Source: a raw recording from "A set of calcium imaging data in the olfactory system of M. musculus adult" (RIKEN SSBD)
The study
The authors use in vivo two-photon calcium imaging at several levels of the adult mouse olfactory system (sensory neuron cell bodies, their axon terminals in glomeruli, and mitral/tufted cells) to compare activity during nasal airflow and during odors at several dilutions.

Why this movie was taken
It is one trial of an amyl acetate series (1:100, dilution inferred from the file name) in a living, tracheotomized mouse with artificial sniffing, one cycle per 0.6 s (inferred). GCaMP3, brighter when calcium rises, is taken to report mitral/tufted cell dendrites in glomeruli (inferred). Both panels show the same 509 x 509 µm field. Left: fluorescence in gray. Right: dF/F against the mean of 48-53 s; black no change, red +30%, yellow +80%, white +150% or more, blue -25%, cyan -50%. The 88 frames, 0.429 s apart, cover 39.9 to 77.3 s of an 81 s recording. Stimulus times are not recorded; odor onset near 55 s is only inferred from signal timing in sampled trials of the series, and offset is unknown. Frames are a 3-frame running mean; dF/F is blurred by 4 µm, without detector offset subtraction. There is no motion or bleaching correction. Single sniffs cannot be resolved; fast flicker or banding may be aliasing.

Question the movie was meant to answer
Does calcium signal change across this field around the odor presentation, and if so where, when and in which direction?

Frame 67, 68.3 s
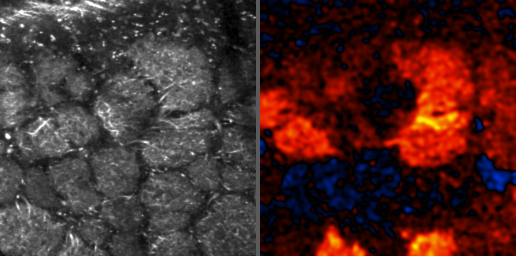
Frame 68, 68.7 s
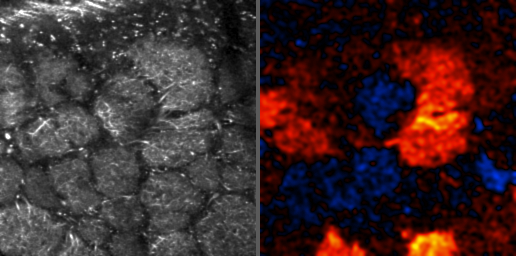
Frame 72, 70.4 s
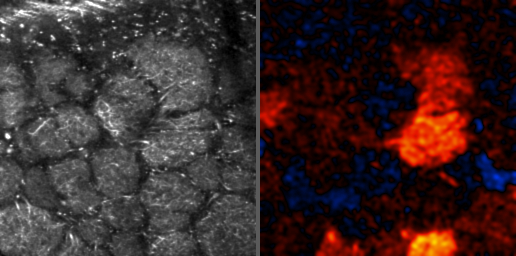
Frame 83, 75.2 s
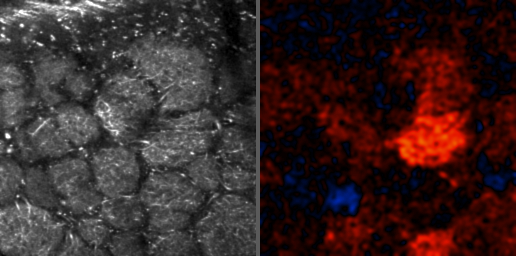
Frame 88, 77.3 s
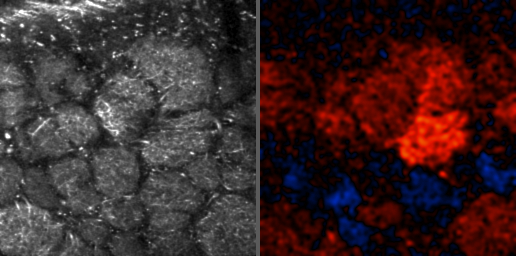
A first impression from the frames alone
Rank reversal: a moderately driven glomerulus regains calcium and outlasts the strongest responder. Frames: after the 67.4 s switch the elongated tuft rises from about +25% to +38% and is still near +30% at 77.3 s. The deep-edge tuft, which had reached about +130%, drains to near baseline. Established knowledge: GCaMP3 decays well within this time, so retained calcium from the first response cannot explain a renewed rise. Inference: the input must continue or return. High-affinity receptors could be reading residual vapor after desensitization at the high concentration is relieved, or feedback inhibition could be lifted. Airflow drive is a third option. Recovery as concentration falls would make the late phase a readout of affinity that the peak hides.

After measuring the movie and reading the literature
One smell unit rises again after odor stops
In a mouse smelling amyl acetate, the signal in one unit of the smell-processing brain region sags during the odor, climbs again for about five seconds after the odor appears to stop, and ends above the unit that had responded most strongly, in all three recordings of the same spot.

The cause is untested: all three movies share one odor, dilution and field, with no clean air trial, odor trace or sensory-axon imaging. What is seen is a change of rank between two glomeruli, in 3 of 3 trials of apparently one animal.

E, the elongated glomerulus below the large superficial one, jumps to about 64% after odor onset, sags to about 25% within a few seconds, and stands at about 34-36% some 5 s after the odor seems to stop. Deep, the strongest, peaks at 116-120% and drains to 3-20%. They cross at 72.6-73.4 s. E gains 9.4, 10.5 and 10.2 points while Deep loses 24-34; baseline blocks differ by at most 1.6 points. Of 8 regions still driven late in the odor, only E rises. The gray panel agrees and drift is negligible. Averaging cannot have made it: non-overlapping frames rise in 9 of 9 subsets, by 5.8-13.6 points. A looser outline, including a falling upper band, gives only 3.7-6.4 points.

The first reading needs two corrections: Deep's mean peak is below 130%, and E does not rise at the switch. E is half-risen at 69.6-70.3 s, after its neighbor G172 has half-fallen at 67.2-67.7 s.

Stored calcium does not explain a renewed rise: G172 empties with a time constant of 0.6 s. Input must return or be unmasked (inference). I slightly favor sensory input recovering from adaptation in lingering odor, because E's sag is fast (0.8-1.2 s) and its return is slow. Against this, its sag is no deeper than in Lft, which falls late, and two other glomeruli that sag as fast or faster recover by 4 points at most. Release from inhibition is nearly as likely: suppressed regions recover at the same switch, 0.6-2.2 s before E. Airflow and uneven odor clearance remain open.

The affinity claim is unsupported. Deep begins no later than E, and threshold was not measured.

The nearest paper opened, PMC4219419, already shows phasic-then-tonic responses and occasional mitral off-responses; PMC8059884 shows slow input dynamics. What remains is one glomerulus re-rising after offset and passing the strongest. Patterson 2013 and Lecoq 2009 could not be opened, and the source paper was not found; any could contain it. I call this a reproducible new case of a known kind.

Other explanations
(1) Release from inhibition inside the bulb, or persistent mitral/tufted discharge, about 0.35. For: suppressed regions recover at the same switch in 3 of 3 trials (bottomL +10.5 to +13.2, above baseline; LL +6.9 to +10.6; LR +5.1 to +7.7). Against fast release: they half-recover before E, by 0.6-2.0 s for bottomL and about 1.9-2.2 s for LL, and E hardly moves while its neighbor G172 shuts off. The 0.6 s lag in the main trial is about one to two frames within a 3-frame mean, so it is weak evidence. Deep's main fall is not the trigger: the mean E trace is rising at 69-71 s while Deep is near 45%.
(2) Airflow or line change at odor offset driving mechanosensitive input, about 0.1. For: offset transients at several sites. Against: the rise is slow and confined to 1 of 8 driven regions. No clean-air trial exists to exclude it.
(3) Slow odor or impurity arrival, or a nasal compartment with different odor kinetics, about 0.1. Nothing in the movie separates it from the favored reading.
(4) Artefact, <0.03. Drift 0.15 px or less, stable sharpness, few saturated pixels; bleed-through sources fall. Details under tried and rejected.
(5) Retained calcium or slow GCaMP3 decay, <0.05 for the rise; it could contribute to Deep's slow tail.

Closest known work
Nearest opened: PMC4219419 (passages). Two-photon imaging; tufted cells show a phasic response then a weaker tonic state with no 'off' responses, mitral cells are heterogeneous and occasionally show off-responses. Same: phasic-then-tonic and off-type responses. What is left as new, among passages read: one glomerulus that responds, sags, climbs again seconds after offset and passes the strongest responder.
PMC8059884 (passages): glutamate input to mitral/tufted dendrites is transient, prolonged or slowly facilitating, including slow return after offset. Same: glomerulus-specific slow dynamics already at the input. Differs: no post-offset re-rise in passages read. It cites Matsumoto 2009 (odor-induced persistent mitral discharge).
PMC8369031 (review, passages): an illustrated more sensitive ORN attenuates to a second pulse and recovers fully in 4 s; ORNs can go silent when background is high. Same: mechanism and timescale. Differs: not post-offset mitral/tufted output.
PMC11908152 (passages): nearly half of mitral/tufted glomeruli fall at higher concentration, more so the sensitive ones, explained by inhibition; it would predict a larger response as concentration falls (inference). Differs: separate concentrations, not washout.
PMC3578271 (passages): OFF and inhibited juxtaglomerular neurons to isoamyl acetate. Differs: interneurons, transient.
PMC3610170 (passages): offset responses in awake mice can come from sniff bursts. Differs: sniffing here is taken to be imposed.
PMC7198493 (passages): depolarization-induced silencing of receptor neurons, mainly without OMP. Mechanistic only.
Not opened, titles or citations only: PMC3761593 (Patterson 2013, 'persist as an odor afterimage') and PMC6666444 (Lecoq 2009, 'Peripheral adaptation codes for high odor concentration in glomeruli'). Either could contain this result.

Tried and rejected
Could processing have made it? The 3-frame mean spans about 1.3 s and cannot create a rise lasting about 4-5 s; in non-overlapping subsets the rise stays positive in 9 of 9. It does blur onsets and lags. Sniff aliasing at a beat of about 1.5 s (calculated) should not give the same slow rise in three trials, but exact sniff timing is unknown. The excerpt ends at 77.3 s of 81 s, so how long E stays high is unknown. Color coding is excluded by the gray panel; missing offset subtraction scales amplitudes but cannot reverse the crossing, which survives dark subtraction. Drift, focus and saturation and bleed from Big and G172 are rejected. Bleaching would lower, not raise, E. Deep's decline as trigger is rejected by timing. 'Strong sag marks the recovering glomerulus', which I first used as support, is dropped: sag depth is ordinary. 'Fast sag predicts return' fails in two glomeruli and is not supported by a third, (80,190). A small dip in E just after offset appears in 2 of 3 trials and is not relied on.

